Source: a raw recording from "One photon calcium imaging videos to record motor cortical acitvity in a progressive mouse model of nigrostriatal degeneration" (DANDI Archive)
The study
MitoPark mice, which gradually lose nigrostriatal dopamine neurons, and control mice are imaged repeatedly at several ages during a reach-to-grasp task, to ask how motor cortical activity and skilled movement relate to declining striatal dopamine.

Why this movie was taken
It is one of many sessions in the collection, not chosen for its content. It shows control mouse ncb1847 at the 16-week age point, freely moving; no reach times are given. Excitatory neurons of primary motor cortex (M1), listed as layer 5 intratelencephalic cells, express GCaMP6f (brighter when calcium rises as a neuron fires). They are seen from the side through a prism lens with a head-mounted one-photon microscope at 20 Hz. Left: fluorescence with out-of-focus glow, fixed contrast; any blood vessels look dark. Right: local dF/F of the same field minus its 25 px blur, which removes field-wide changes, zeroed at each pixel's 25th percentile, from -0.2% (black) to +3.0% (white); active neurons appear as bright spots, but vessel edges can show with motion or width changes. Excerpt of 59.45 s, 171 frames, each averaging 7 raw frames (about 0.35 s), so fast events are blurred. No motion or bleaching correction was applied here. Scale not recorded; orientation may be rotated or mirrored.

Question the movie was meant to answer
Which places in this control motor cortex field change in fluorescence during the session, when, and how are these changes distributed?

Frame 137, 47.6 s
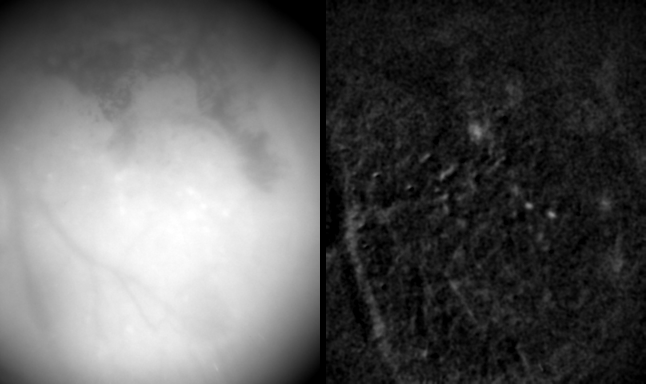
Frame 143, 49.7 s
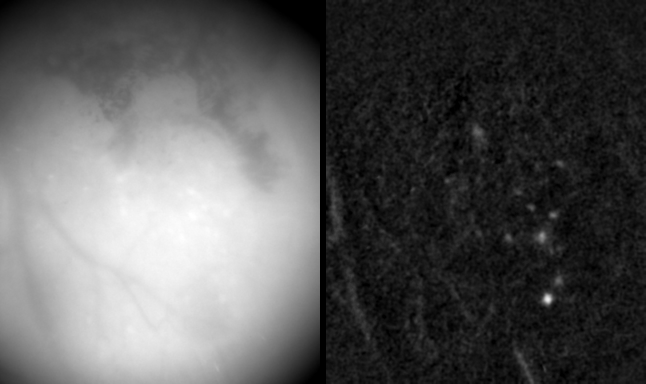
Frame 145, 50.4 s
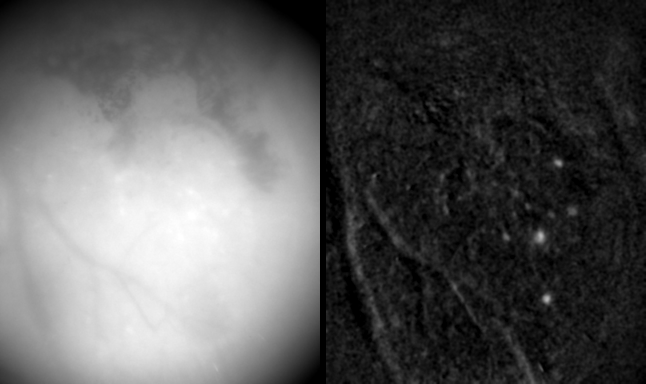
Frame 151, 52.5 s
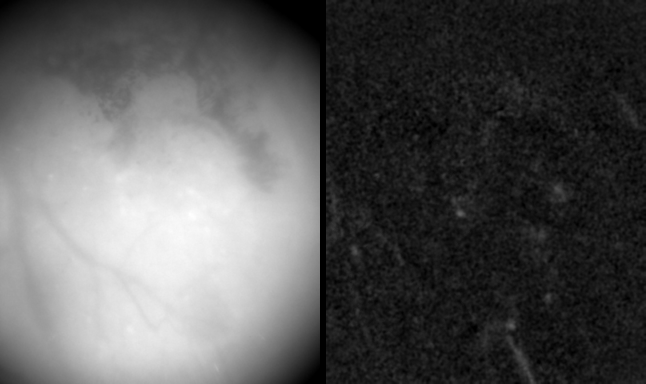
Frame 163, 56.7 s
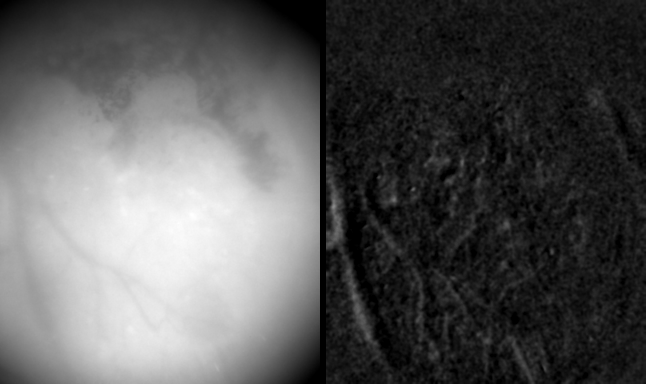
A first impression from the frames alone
One vessel segment changes to a lasting bright state while the others only shift. Seen: from about 47 s this stretch brightens along its centre. It is clear at 49.7 s and still bright at 52.5, 54.2 and 59.5 s, when most other vessel edges are faint or absent, and the notes put its earlier level near zero. Known: blood absorbs excitation and emission light, so narrowing, less blood or altered oxygenation can raise the signal. Inference: a local vascular change, next to the end of the late active group, is more likely than sideways displacement. A local focus change or slow drift is still possible, and any link to the neurons rests on one event.

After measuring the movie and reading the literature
A tiny brain vessel suddenly loses its darkness
In one recording of a freely moving mouse, one thin cortical vessel lost much of its dark appearance within about a second and stayed bright for the last ten seconds, most likely because fewer red blood cells filled it, although no blood marker was available to prove this.

Neurons expressing GCaMP glow, and vessels crossing that glow look dark because red cells absorb light. In this one recording of a control mouse, one thin vessel near the bottom edge of the motor cortex field loses much of that darkness late in the clip. No blood label, flow measure or calcium-independent channel exists, and width could not be fitted, so the cause is inferred.

The change itself is solid. All 29 late frames are brighter than all 134 early ones, frames matched for tissue position keep the step (0.46), and none of 3000 random lines comes near it. The raw left panel shows it without the percentile zeroing or blur subtraction used to make the right panel, so that processing did not create it. Averaging seven raw frames limits timing to 0.35 s but cannot produce a ten-second plateau. The excerpt does hide the recovery, so "lasting" means to the end of the clip. The parallel vessel, sibling branch and sharpness stay constant, though three connected stretches rise slightly within noise. The first reader's onset of 47 s was motion flicker; the step is at 49.3-50.0 s.

Order favours a change carried by blood. Nine bins along the segment rise from edge to junction (r 0.79, p 0.002), and the loop beyond brightens at frame 146 above every earlier frame, then clears. This is modest evidence: eight bins differ by one frame, and another estimate was not monotonic. At about 22 s the segment alone shows its highest, then its lowest, earlier values; spread to the loop and trunk was not confirmed.

I judge fewer red cells entering the vessel most likely, at about 65%, ahead of narrowing of the segment (17%), local focus change (8%) and calcium in an overlying cell (7%). A plug, an upstream constriction or plasma skimming would look alike, and a full stop of flow is not shown. The nearby neuron is not a repeatable trigger: an earlier burst left the vessel unchanged.

None of five other movies has a comparable thin brightening; one has a thin dimming line. Injected steps were recovered in 87 of 100 trials, so the scan was able to see one, though visible vessels are few in the two MitoPark movies.

The record and the passages read from the likely source paper mention no such event. Brief capillary stalls in mice are known, mostly under 8 s, and reduce local oxygen. What remains new is one example read from neuronal fluorescence in a moving animal. The rest of the 20 Hz file should show whether the vessel refills.

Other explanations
1. Sideways movement: about 1%. Step unchanged by matching and regression.
2. Focus change or slow drift: about 8%. Against: abrupt, parallel vessel about 25 px away and sharpness unchanged. For: the segment is at the field edge, and the sharpness test was in y 200-330, not over the segment itself.
3. Narrowing of the segment itself: about 17%. Against: rise in 1-2 frames and a loop pulse that clears. Width could not be fitted, so not excluded.
4. Calcium in a dendrite, axon or vessel-wall cell along the vessel: about 7%. Against: flat plateau without decay, match to the dark axis, loop pulse. No reference channel.
5. Oxygenation alone: about 2%. Not tested.
6. Triggered by the neuron at x 221,y 297: not supported. Of 3 bursts, 1 (from frame 138) precedes the step. The burst at frames 95-104 (peak 130 against 161) gave no change; the third (from 158) falls when the segment is already bright and is uninformative. Pre-event correlation -0.14.

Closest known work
Nearest opened: PMC10495839 (opened in part), Bessel two-photon imaging of capillary stalls; most last under 8 s. Same: brief single-vessel interruptions, healthy mice included. Differs: dedicated two-photon vascular imaging of roughly 200 capillaries at once. Left as new here: only the unlabelled readout from the shadow in neuronal GCaMP fluorescence in a freely moving mouse, one event.
PMC12340613 (opened in part): spontaneous stalls in awake healthy mice drop capillary oxygen; notes that downstream occlusions can disrupt haematocrit. Differs: oxygen probe, direct red-cell flux.
PMC8962364 (opened in part): more capillary stalling after pericyte loss, OCT angiography. Differs in method and model.
PMC6327063 (opened in part): portable microscope with GCaMP plus separate haemoglobin and speckle channels; passages read show no single-vessel red-cell loss.
PMC5919759 (not opened): natural obstructions over 20 min in mouse cortex.
PMC9204343 (not opened): neural activity and recanalisation of plugged capillaries.

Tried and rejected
Rejected: onset at 47 s (motion flicker). Rejected: sideways motion. Rejected: the neuron as a repeatable trigger. Withdrawn from my first draft: an echo in the trunk and an episode running along the whole path at 22 s; neither loop nor trunk exceeds noise then, and the trunk peak at frame 146 is matched by an earlier frame. Not usable: segment width fits (bounds reached) and flow speed (0.35 s bins, scale unknown). A darker upper segment at 46.9-49.3 s might be packed cells but overlaps motion. A late brightening at x 305,y 115 (0.63 falling to 0.12) and a dimming line in rec_16238375 were not pursued. The first scan gave no output and was rerun.

